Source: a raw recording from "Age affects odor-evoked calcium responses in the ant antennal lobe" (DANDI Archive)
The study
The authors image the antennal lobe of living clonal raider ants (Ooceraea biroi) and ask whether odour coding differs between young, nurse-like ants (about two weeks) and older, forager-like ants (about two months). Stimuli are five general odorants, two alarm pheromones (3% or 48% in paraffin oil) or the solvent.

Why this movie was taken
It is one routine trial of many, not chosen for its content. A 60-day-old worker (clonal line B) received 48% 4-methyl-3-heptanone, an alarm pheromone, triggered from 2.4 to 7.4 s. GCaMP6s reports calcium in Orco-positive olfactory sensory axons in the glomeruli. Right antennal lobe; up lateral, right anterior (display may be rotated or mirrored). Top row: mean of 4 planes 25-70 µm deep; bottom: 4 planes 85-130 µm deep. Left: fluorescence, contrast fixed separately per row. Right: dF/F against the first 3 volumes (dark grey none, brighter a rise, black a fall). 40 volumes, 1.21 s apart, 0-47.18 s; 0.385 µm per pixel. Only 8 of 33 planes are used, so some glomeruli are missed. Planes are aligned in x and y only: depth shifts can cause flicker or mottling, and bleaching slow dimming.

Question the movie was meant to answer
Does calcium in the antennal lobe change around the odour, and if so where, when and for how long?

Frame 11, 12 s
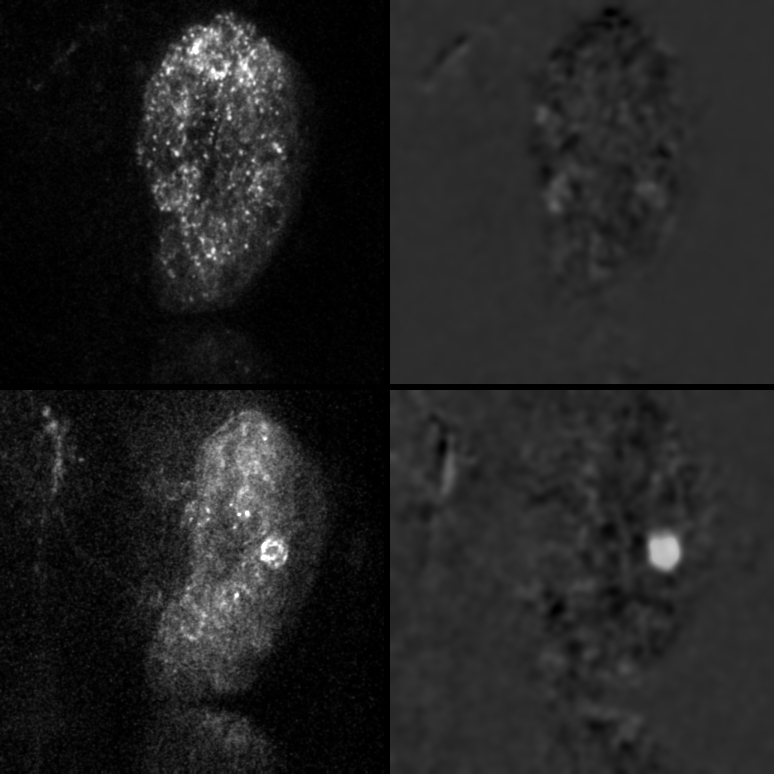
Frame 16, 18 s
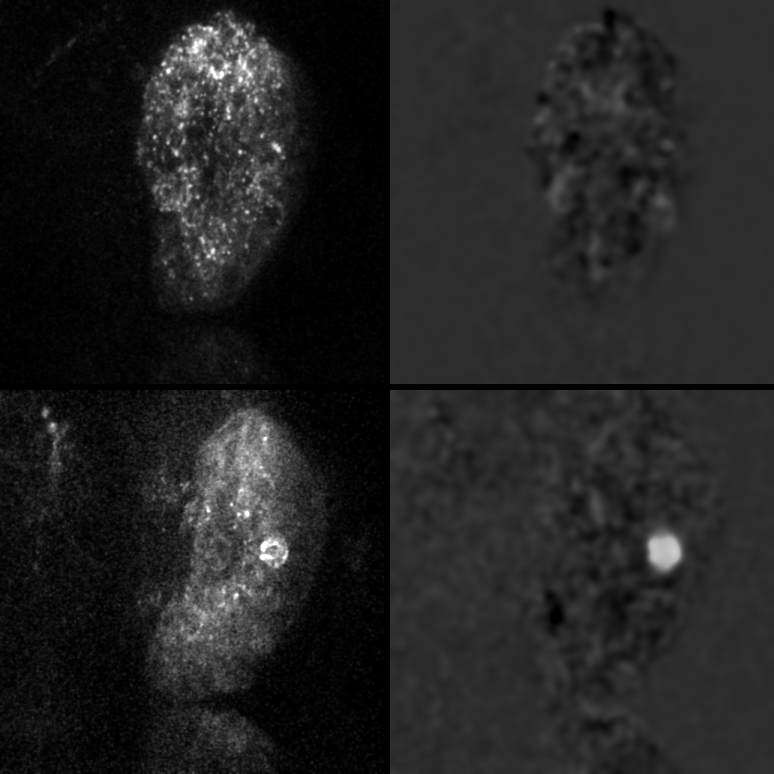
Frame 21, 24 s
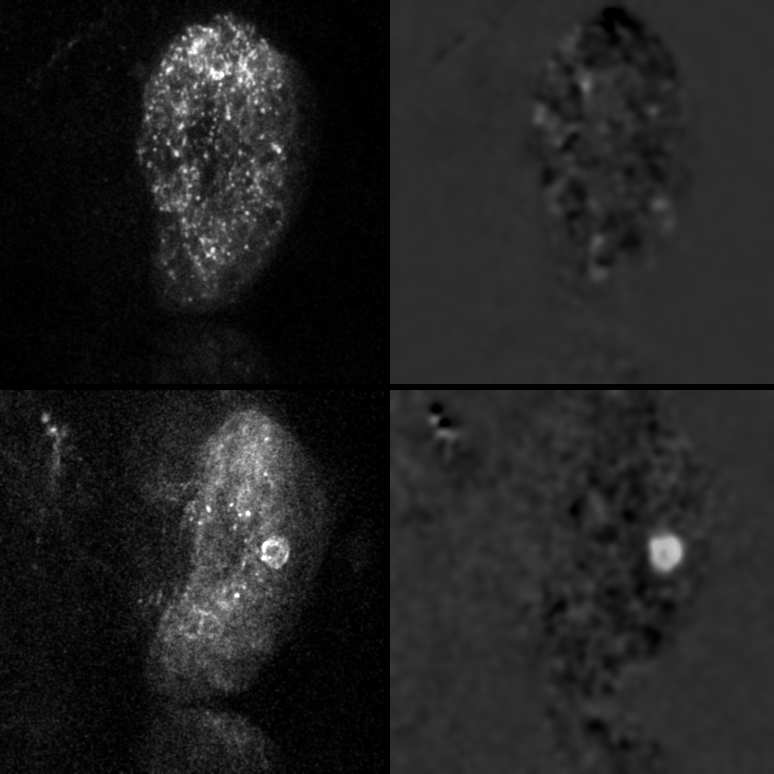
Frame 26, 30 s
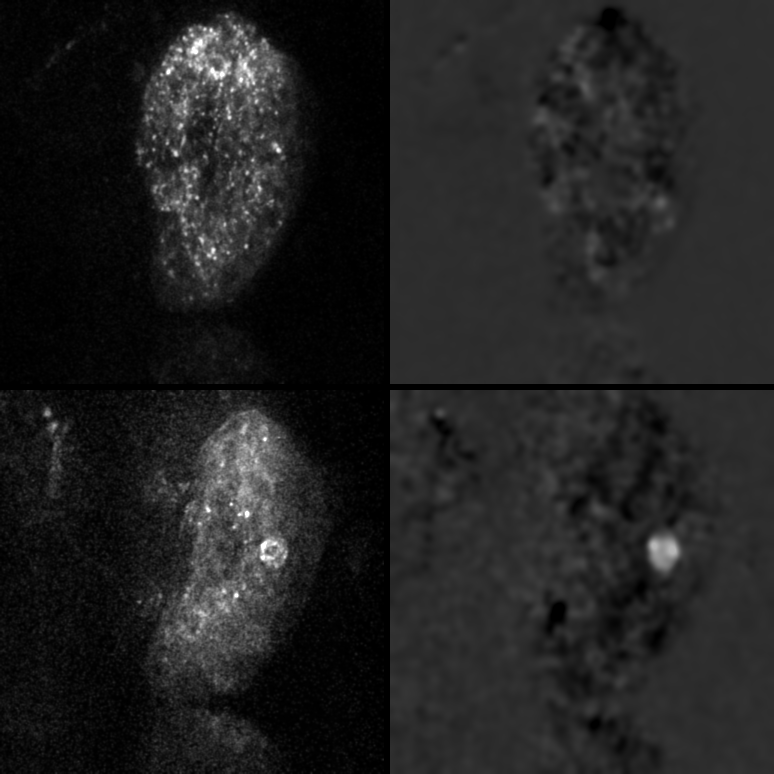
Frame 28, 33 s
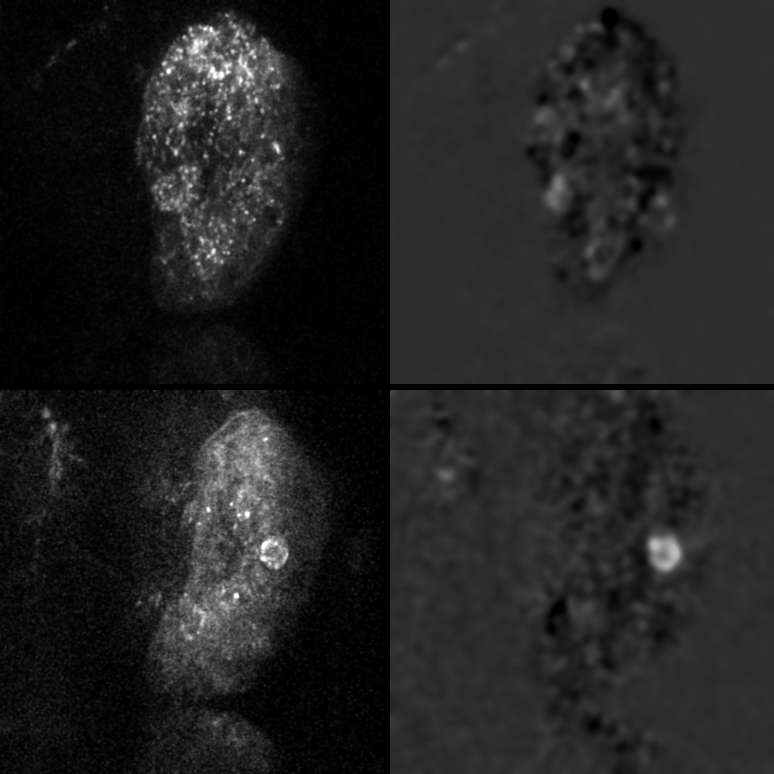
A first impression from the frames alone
Sensory-axon calcium forms a long flat plateau, then falls slowly, outlasting a 5 s alarm odour by about 40 s. The dF/F patch is near maximum by about 10 s, stays almost flat to about 23 s, then falls slowly, with about half the excess left at 47 s. A flat plateau followed by a late fall differs from a simple exponential decay. That shape suggests near-saturating drive (receptors, terminal calcium or indicator) while lingering pheromone slowly falls below saturation, or self-sustained firing or slow clearance. GCaMP6s kinetics alone are too fast. My summary mentions another recording from the same ant and odour that was nearly back to baseline by 47 s, so the duration may vary between trials.

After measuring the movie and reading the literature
Alarm-odour signal outlasts the puff by about 40 seconds
In four of four recordings from three ants, a five-second puff of alarm odour left calcium raised in one deep smell-processing unit for tens of seconds, but a strictly flat top was clear in only one recording and its cause was not tested.

What cannot be tested here comes first. Odour at the antenna, antennal firing, the lower dose, solvent and the remaining 25 planes were unavailable. The cause of the long signal is therefore untested.

What is seen is solid. In this ant, calcium in the sensory axons of one deep ring-shaped glomerulus roughly doubles, stays at 96-108% above baseline from 9.7 to 23 s, then falls, leaving about half in well-focused volumes at 42-47 s. Compressed display and clipping do not make the flat top. Late flicker is depth motion, but no depth shift accompanies the start of the fall. 

A long response appears in 4 of 4 alarm-pheromone recordings from three ants: none of 300 random lobe discs in any of them matched the chosen unit at 17.5-25 s. These units were chosen because they responded, and identity across ants is not proven. The ring does not respond in 1 of 1 ethylpyrazine trial of the same ant. A clear flat top is found in 1 of 4. The same ant's second trial is rounded and lower, with a raw slope of -1.60 %/s over the same interval, and falls to half by about 35 s rather than 46 s. A young ant given 3% ethylpyrazine also shows a slow tail, so tails are not special to alarm odour.

Does the shape show saturation? No. Two slow linear stages describe the main movie as well as hold-then-fall and describe the repeat best. But the evidence is mixed: hold or saturation wins in some fits of the other two ants, depending on normalisation. Saturation stays possible. In the repeat, a weaker patch falls to half by about 14.5 s while the ring lasts to 35 s. That is one pair, and a more sensitive channel would also track lingering odour longer. Averaging four planes may blend units and alter the shape.

The paper's Figure 3 caption indicates that such time courses are plotted, and its AUC includes frames 6-40; it discusses slow decline only for 3-hexanone in PG_b. In flies, 5 s odours already give 40-90 s axon-terminal calcium signals with a store-dependent part, and prolonged post-odour calcium is common. What remains is a single-trial shape and its variation between two trials: real, modest, and a case of a known kind.

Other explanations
1. Near-saturating drive (receptor or terminal) while odour slowly clears, the first reader's main idea: about 25%. For: flat top in main; hold or saturation preferred in some fits of two other movies. Against: no flat top in the same-ant repeat; linear model adequate there and in main. 2. Self-sustained firing or store-released presynaptic calcium dominant: about 12%. For: precedent in fly axon terminals (PMC3226658). No test here. 3. Indicator saturation: about 5%. Against: peak differs within one ant (1.03 vs 0.63), but depth placement may differ and four-plane averaging dilutes the signal, so this is weak. 4. Clipping, display compression, drift or bleaching producing the whole event: under 3%. 
Within-trial comparison, rec_16048882: a second patch (x,y 256,89) falls to half by 14.5 s (bootstrap 13.3-20.6) and the ring by 35.1 s (32.7-36.3). But the patch is weak (0.22 against 0.76), and 40 of 300 random discs match its late level. It is one pair in one trial, and a more sensitive channel would also follow lingering odour longer; it does not separate the rivals.

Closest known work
Nearest: PMC11265976 (opened): same experiment, odour and axon signal, probable time series in Fig. 3; slow decline discussed only for 3-hexanone in PG_b. Left as new: at most the single-trial shape (plateau to 23 s, half left at 47 s) and its variation between two trials of one ant. 
PMC3226658 (opened): fly ORN axon terminals, 5 s odour, first responses about 40-90 s by odour, with a store-dependent second component; differs in species, aequorin probe, general odours, and it tested mechanism. 
PMC5960692 (opened): 'prolonged' post-odour calcium is a common class in fly ORN axons, with PID-checked pulses of 10 s; in most glomeruli positive responses reach baseline within the 20 s recording. 
PMC6581506 (opened): ORN terminal calcium stays sustained during odour, unlike firing; not a 40 s post-odour tail. 
PMC4994068 (opened): intense odour prolongs OSN firing, sharpened at terminals. 
PMC2841603 (opened): Camponotus projection neurons, slow return over several seconds, some prolonged tonic responses. 
The 2023 paper on 90-day-old ants could not be opened under the id I recalled (PMC10334690) and may show this response.

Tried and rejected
Display compression, clipping, a depth shift at 23 s and chance or lobe-wide change (0 of 300 discs in each of 4 movies; 183 of 300 match in the ethylpyrazine control) do not explain the event. A single exponential from 10.9 s is worse than plateau plus exponential (AICc -133.5 vs -155.7), but that null is too narrow: the two-stage linear model largely removes the advantage in main. Automatic peaks at the frame edge in the ethylpyrazine movie lie outside the lobe and were not used. Other rec_16040896 patches swing together with depth motion and were not used. Could projection have made it? Four planes 15 um apart are averaged and x,y aligned only: this dilutes amplitude, could mix neighbouring units with different kinetics, and could round or flatten the curve; not testable without all 33 planes. It cannot readily create a compact, odour-linked rise in 4 of 4 movies.

